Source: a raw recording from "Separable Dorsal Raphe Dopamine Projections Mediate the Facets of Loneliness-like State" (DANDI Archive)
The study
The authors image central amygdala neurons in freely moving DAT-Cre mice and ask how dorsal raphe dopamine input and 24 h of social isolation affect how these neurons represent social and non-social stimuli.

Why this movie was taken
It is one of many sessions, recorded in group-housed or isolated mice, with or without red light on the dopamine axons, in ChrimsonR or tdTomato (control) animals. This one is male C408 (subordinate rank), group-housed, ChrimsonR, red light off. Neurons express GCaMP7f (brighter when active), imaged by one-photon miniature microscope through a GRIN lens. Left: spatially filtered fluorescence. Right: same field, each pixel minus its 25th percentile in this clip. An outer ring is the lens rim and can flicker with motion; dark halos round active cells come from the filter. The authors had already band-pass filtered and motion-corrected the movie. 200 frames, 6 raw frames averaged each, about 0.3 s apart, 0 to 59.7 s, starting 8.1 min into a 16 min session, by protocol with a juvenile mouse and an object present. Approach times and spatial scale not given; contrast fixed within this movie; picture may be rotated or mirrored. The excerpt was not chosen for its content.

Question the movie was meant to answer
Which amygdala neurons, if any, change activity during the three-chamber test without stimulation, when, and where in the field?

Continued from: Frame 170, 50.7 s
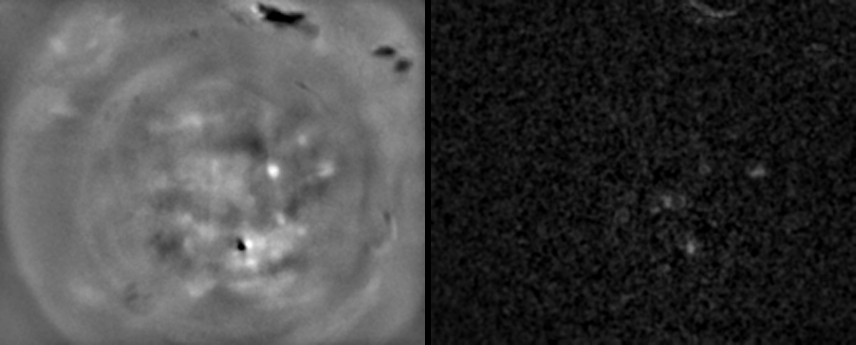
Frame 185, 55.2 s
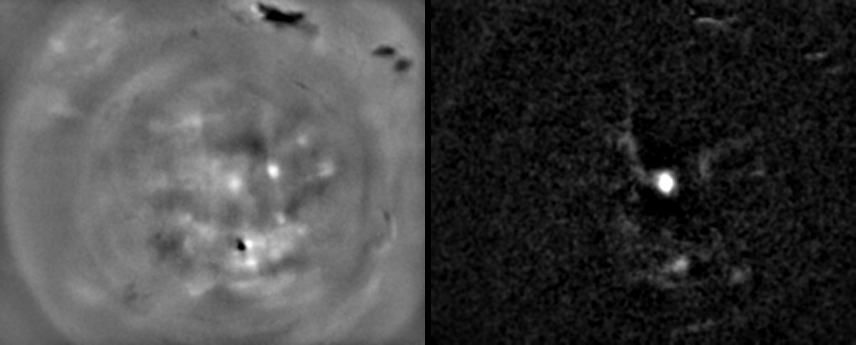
After a near lull, one neuron fires what is probably the strongest burst of this stretch. The lower soma fades by 51.6 s, and a close neighbour nearer the dark spot, at the position of the cell active at 16.8 s, flares at 52.2 s and is weak again by 52.8 s, consistent with a brief spike burst. The paired source's glow and the cell nearer the rim also fade. By 53.7 s only a diffuse glow below the dark spot remains, although the rim marks are strong, so motion again fails to create soma-like signals.

By 54.6 s, weak sources appear below the dark patch, just below the small dark spot and farther toward the rim. Only the first escalates: by 55.2 s it is intense in both views, a rise that implies dense spiking. It is the soma active at 32.4 s and again at 38.7 s, about one soma width from the one that fired at 47.4 s. The two lower sources hold or dim, so any shared input drives the cells very unequally.

The curved strands flanking the bright soma border its dark surround on both sides and change shape, so filter-halo edges probably contribute. A similar strand was already visible at 54.3 s, before the burst, so neuropil or motion must play some part; they are weak evidence for dendrites.

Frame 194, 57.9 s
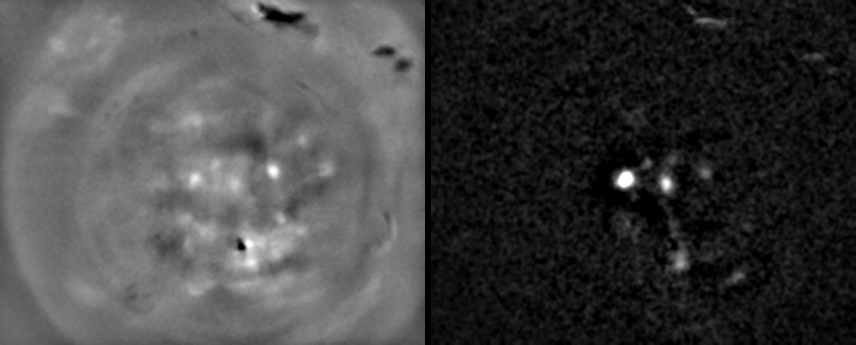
The strong burst spreads into wider but staggered recruitment, then another neuron takes over. The soma below the dark patch stays intense through 57.0 s, probably from continued spiking, and is clearly dimmer by 57.6 s as firing falls and calcium is cleared.

The neuron just below the small dark spot, the spot-side member of the 7.8 s pair, brightens sharply at 55.5 s, dims, and surges again at 57.0 s. A second compact source nearer the dark spot rises with it from 55.5 s, peaks at 56.1 s and fades by 57.0 s. The different later courses support two neurons with separate bursts. The source farther toward the rim strengthens at 56.1 s and holds until 57.6 s, and a small source on the other side of the main soma peaks briefly at 56.1 s. Shared input is possible, but the peaks differ.

By 57.3 s, a neuron beyond that small source, not distinct at 57.0 s, is strong, and by 57.6 s it is intense in both views, implying dense fresh spiking. It lies exactly where a neuron burst twice at 27.3 to 28.8 s, so the same cell has probably been recruited again in new company.

The flanking strands largely fade by 56.4 to 57.0 s while the soma stays bright, which also argues against filter halo alone. A new strand toward the lower soma could be a process, but shows no connection.

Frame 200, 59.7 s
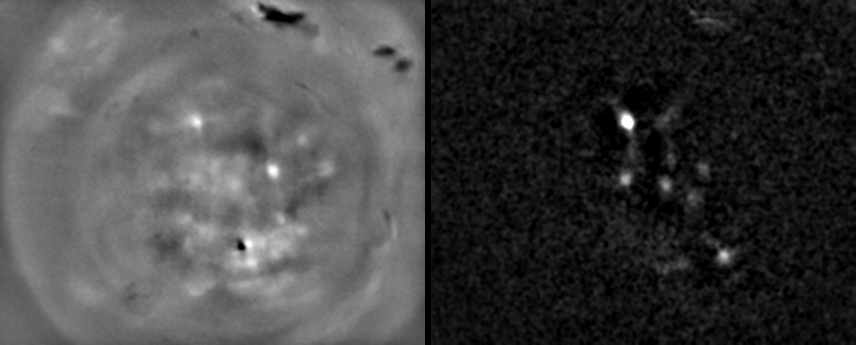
The wide recruitment winds down and two other neurons start firing just as the clip ends. The intense neuron beside the main soma dims steadily from 58.2 s and is only modest by 59.7 s, as expected when a burst stops and calcium is cleared. The main soma fades more slowly, so it may still fire a little. The cell at the edge of the dark patch, about two soma widths above it, jumps at 58.2 s while the main soma dims, then fades by 59.1 s. Its position matches its earlier bursts at 12.9, 26.4, 33.0 and 48.3 s, each in different company.

A source on the rim side of the lower soma, distinct from the one fading there, emerges at 59.1 s and strengthens. The higher neuron, absent at 59.1 s, is clear at 59.4 s and intense in both views by 59.7 s with little rim motion, implying dense spiking. It is at the same position as the neuron that fired nearly alone at 18.3 to 20.4 s. The strand below it could be a process or a filter-halo edge.

Over the minute, activity stayed sparse, with changing, partly overlapping sets of cells. Without approach times, none can be assigned to the juvenile or the object.

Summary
The central amygdala holds intermixed, mostly inhibitory neurons. When one fires, calcium enters and GCaMP7f brightens; when firing stops, calcium is cleared and the signal fades over about one to a few seconds. Here the group-housed mouse's own inputs set the activity, because dopamine axons were not light-driven.

Activity was sparse and passed between changing sets of cells. A lower pair was active together at 7.8 s after staggered onsets, and a higher neuron fired almost alone from about 18.0 to 20.4 s. Several sites overlapped at 28.8 s and 36.0 s, and at least six at 38 to 40 s. At 47.1 to 47.4 s at least three sites rose together beside already active cells, but the group faded unevenly. After a lull at 53.7 s, one soma below the dark patch burst strongly from 55.2 to 57.0 s, and recruitment widened. The higher site became intense again at 59.7 s. Across 18 separated sites, onsets clustered more than when their traces were shifted at random in time (p about 0.002). This pattern fits shared input shaped by each cell's own drive or inhibition, but the movie cannot show that circuitry, and neuropil or behaviour-linked motion could add to the clustering.

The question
The movie answers partly. It shows clearly that some neurons change activity without stimulation, when they do so and where. Most active sites lie in the central field, from the higher neuron through the area below the dark patch to the cells around the small dark spot. Frames at 7.8, 18.3, 36.0, 47.4, 55.2 and 59.7 s show this best. Rim marks move by under about one display pixel and the tissue by the dark spot by about a fifth of one, too little to create compact soma-like signals. Exact cell counts remain uncertain, because neighbours overlap: at least three neurons lie close together between the dark patch and the main soma. The movie cannot tie any event to the juvenile, the object or movement, and with no comparison session it says nothing about dopamine or isolation.

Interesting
1. Several neurons recur in new company. The higher site fires at 18.3 s and 59.7 s, the neuron beside the main soma at 27.3 s and 57.6 s, and the cell at the edge of the dark patch clearly at 12.9, 26.4, 33.0, 48.3 and 58.2 s, sometimes alone. One of the 7.8 s pair fires again at 33.9 s while the other stays quiet. I am fairly sure these are the same sites, less sure each is one cell. Source extraction over the full session, aligned to behaviour, would test whether partners or triggers vary.

2. At 47.1 to 47.4 s at least three separated sites rise together but end differently, and the edge cell joins about 0.6 s late. This could reflect shared excitation or disinhibition with cell-specific termination. My confidence is modest: such a cluster is only borderline in time-shifted traces (p about 0.05). Repeat the test over the full session after neuropil correction, then silence candidate inputs.

3. The standing-bright neuron keeps high fluorescence but shows only weak rises, as at 18.9 s, and its contrast with its surroundings falls by about a tenth at 37 to 43 s, which filter halos from active neighbours or a focus shift could explain. It could fire tonically, express much indicator or handle calcium poorly. The weak modulation is moderately certain; the cause is unknown, and subtraction hides steady firing. Slice recordings from similarly bright cells, plus indicator-level histology, could separate these.

